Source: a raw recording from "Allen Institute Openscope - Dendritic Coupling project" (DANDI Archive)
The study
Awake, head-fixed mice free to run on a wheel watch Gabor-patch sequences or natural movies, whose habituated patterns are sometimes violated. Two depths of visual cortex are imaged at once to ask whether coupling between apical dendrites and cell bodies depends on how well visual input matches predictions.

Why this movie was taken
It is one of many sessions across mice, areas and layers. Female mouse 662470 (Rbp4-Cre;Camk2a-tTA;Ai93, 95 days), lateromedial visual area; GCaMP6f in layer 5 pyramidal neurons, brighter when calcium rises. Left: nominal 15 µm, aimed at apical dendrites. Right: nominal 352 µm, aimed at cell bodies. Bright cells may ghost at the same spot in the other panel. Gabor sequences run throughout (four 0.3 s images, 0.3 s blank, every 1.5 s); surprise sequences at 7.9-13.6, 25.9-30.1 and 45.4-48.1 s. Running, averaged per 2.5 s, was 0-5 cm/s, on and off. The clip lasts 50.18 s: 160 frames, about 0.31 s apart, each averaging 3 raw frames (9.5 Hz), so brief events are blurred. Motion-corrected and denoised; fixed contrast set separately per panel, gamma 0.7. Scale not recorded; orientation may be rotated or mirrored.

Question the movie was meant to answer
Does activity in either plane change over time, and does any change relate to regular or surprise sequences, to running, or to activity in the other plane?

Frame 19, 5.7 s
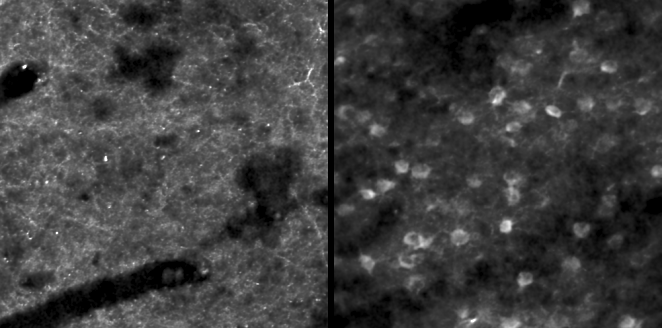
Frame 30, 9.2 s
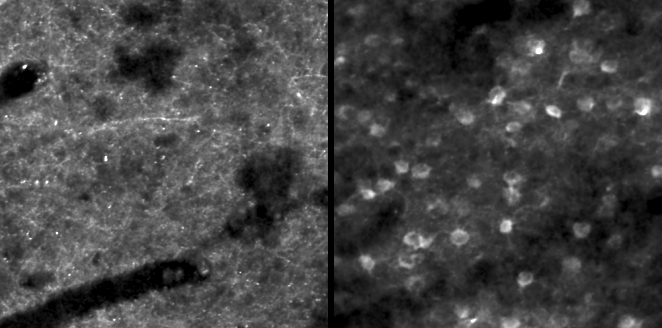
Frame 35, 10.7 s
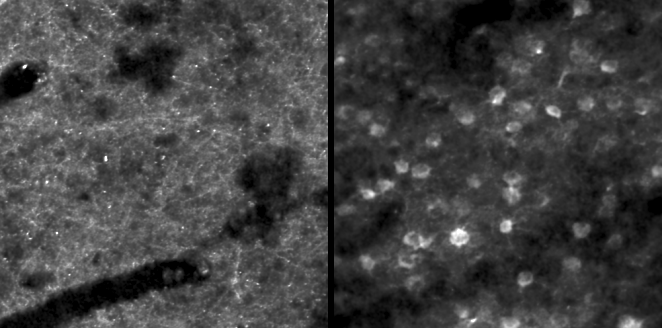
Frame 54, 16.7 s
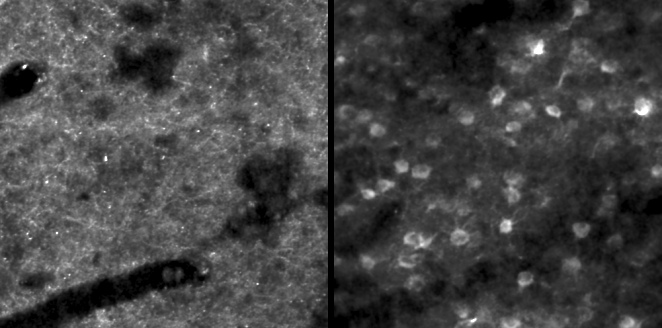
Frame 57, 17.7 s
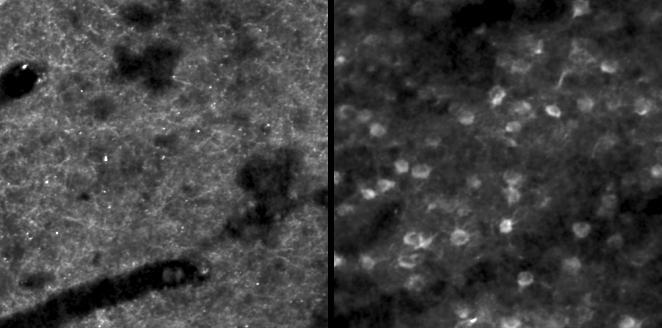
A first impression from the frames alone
Superficial events with no visible soma peak just after a sequence starts, while the edge soma peaks late in it. Seen: these branches brighten with no clear somatic partner at 5.0-5.4, 12.6, 36.6 and 48.6 s. A further short branch, missing from the notes, is bright at 47.0 s. Counting back 1.5 s steps from the stated surprise onsets, sequences start at about 4.9, 12.4, 36.4, 46.9 and 48.4 s, so peaks fall roughly 0.1-0.5 s after onset. The edge soma's flares fall at about 1.0-1.3 s. Inference: apical events may follow the sequence restart, the blank, or delayed feedback from the previous sequence, while some somata answer late images. Known from other work: tufts receive much feedback. Cautions: few events, grouped afterwards; the fork also partly regained calcium late in a sequence (7.6 s); events with candidate somata occur at mixed phases.

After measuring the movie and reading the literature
One cell keeps sequence time; dendrites don't, collectively
One deep cell in a mouse visual area, when it fires, nearly always does so at the same late point of a repeating picture sequence (15 of 16 peaks, in 14 of 33 sequences), but the claim that superficial dendrites instead fire just after each sequence starts rests on a few hand-picked events and is not seen when all detected dendritic events are counted.

The claim that superficial dendrites fire just after a sequence starts came out against the one decisive test possible here. Detected without hand-picking, 27 superficial episodes show no preferred moment in the 1.5 s sequence (R = 0.16, p = 0.49), and none of three other Gabor movies shows early clustering. Whole-session, full-rate and grey-screen tests cannot be run on this excerpt.

What is seen is this. The named branches really brighten, by about 33-67 grey levels and in clear dendritic shapes, 0.12-0.47 s after sequence onset. One soma at the field edge fires late: 15 of 16 peaks lie 1.0-1.35 s into the sequence, the same in both halves of the clip and not at other periods. Interval shuffling gives p = 0.00016, about 0.03 after allowing for 194 regions. It answers only 14 of 33 sequences: precise, not reliable.

The early dendritic group is smaller than it looks. The 48.6 s branch had lit at 5 s, the fork's top peaks late at 7.57 s, and the tapering branch joined an event that rose around or before a sequence start. With three raw frames averaged into 0.316 s, an event can shift across a start, so order relative to onset is unresolved.

Several measurements speak the other way. At one of four thresholds for somatic quiet, five episodes cluster early (p = 0.01 uncorrected), not because somata are quiet then. The fork's top is modulated at the sequence frequency with early phase. And 27 episodes have only 40% power for a 30% effect. I therefore call the dendritic timing unproven and probably chance, not disproved. I also withdrew an argument that superficial regions follow the soma's late phase: ghosts and diffuse signal may explain it.

'No visible soma' is weak evidence of independence. The deep plane is one thin section and the fork is at its edge (inference); in V1 almost all tuft events also appeared in the soma (PMC6974354).

Why the soma fires late is untested. The simplest candidate is a receptive field met by a patch in the third or fourth image, since locations were fixed per image in the earlier OpenScope stimulus (PMC10860604). Surprise (6 of 9 against 8 of 24, p = 0.12) and running (13 of 25 against 1 of 8, p = 0.098) remain open.

The nearest paper opened, PMC10192216, already describes layer 5 somata and dendrites responding to these sequences in V1. What is left is one sharply timed soma in LM: a new case of a known kind.

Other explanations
1. Tuft feedback timed to sequence restart, blank, or previous sequence (about 10%). For: five named events at 0.12-0.47 s; p = 0.01 at one threshold. Against: all 27 episodes uniform, 0 of 3 movies repeat. The versions cannot be separated at 0.316 s per frame. Mechanism untested.

2. Visual response of the fork cell(s) to image A (about 10%). For: 0.1-0.4 s fits visual latency plus GCaMP rise (established knowledge); fork top modulated at phase 0.25. Against: few of about 33 sequences, and the fork top also fires at 1.17.

3. Dendritic events truly uncoupled from the soma (about 5%). Against: the deep plane is one thin section and the fork is at the field edge, so its soma may lie elsewhere (inference); Francioni et al. found almost all tuft events in the soma.

4. Noise, motion or crosstalk makes the named branch events: unlikely, given shape and 6.7-14.6 robust SD. Crosstalk does occur: the edge soma ghosts in the superficial plane at (114,310), derivative r = 0.83.

5. Edge soma as surprise or running cell: responded in 6 of 9 surprise and 8 of 24 regular sequences (p = 0.12); 13 of 25 with running, 1 of 8 without (p = 0.098). Neither established.

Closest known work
Nearest: PMC10192216 (passages opened). Same: 1.5 s A-B-C-D-gray stimulus; L5 somata and ~20 µm dendrites; somatic and dendritic ROIs both respond clearly to the sequences. Differs: V1, the two depths in separate mice, no compartment phase contrast in passages read. Left as new: one sharply timed L5 soma in LM.

PMC10860604 (passages opened): pattern-violation responses change oppositely in somata and distal dendrites; cautions that patch locations and receptive fields shape single-cell responses. Differs: surprise against regular, not phase.

PMC6974354 (passages opened): V1 L5 soma, trunk and tuft; almost all tuft events also in the soma. No sequences.

PMC10849505 (passages opened): V1 L2/3 somata, activity timed within learned four-image sequences and the gray interval. No dendrites or layer 5.

PMC10244179 (search result only, not opened): LM feedback engages active dendrites in V1.

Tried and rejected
- My own first argument, that the best sequence-locked superficial ROIs share the edge soma's late phase, is withdrawn. Of 36 such ROIs, 3 sit near the edge soma's ghost, 7 correlate with it above 0.5, and 5 match the deep plane at the same spot above 0.5. They fall into 24 correlation clusters, late mostly in the upper field and anti-phase (0.63-0.73) in the lower, as diffuse signal, residual motion or my plane-median subtraction could make (inference). One, the fork top, prefers 0.25.
- Plane-wide split: the folded mean of both planes dips in the same mid-sequence bin.
- ROI-wise Rayleigh test: its activity filter missed the edge soma, a failed positive control, so it was dropped for power at 0.667 Hz, which finds it (12.3). The natural-movie control is about 1 SD above off-frequency power, so weak locking in that test is not trusted.
- 'Somata happen to be quiet early': rejected.
- Display faults: saturation about 0.03%, no duplicate frames, slight slow brightness drift.
- Fork, top and lower-right branches as one cell: together at 5 s, not at 12.6 or 48.6 s; two cells or local events, unresolved.

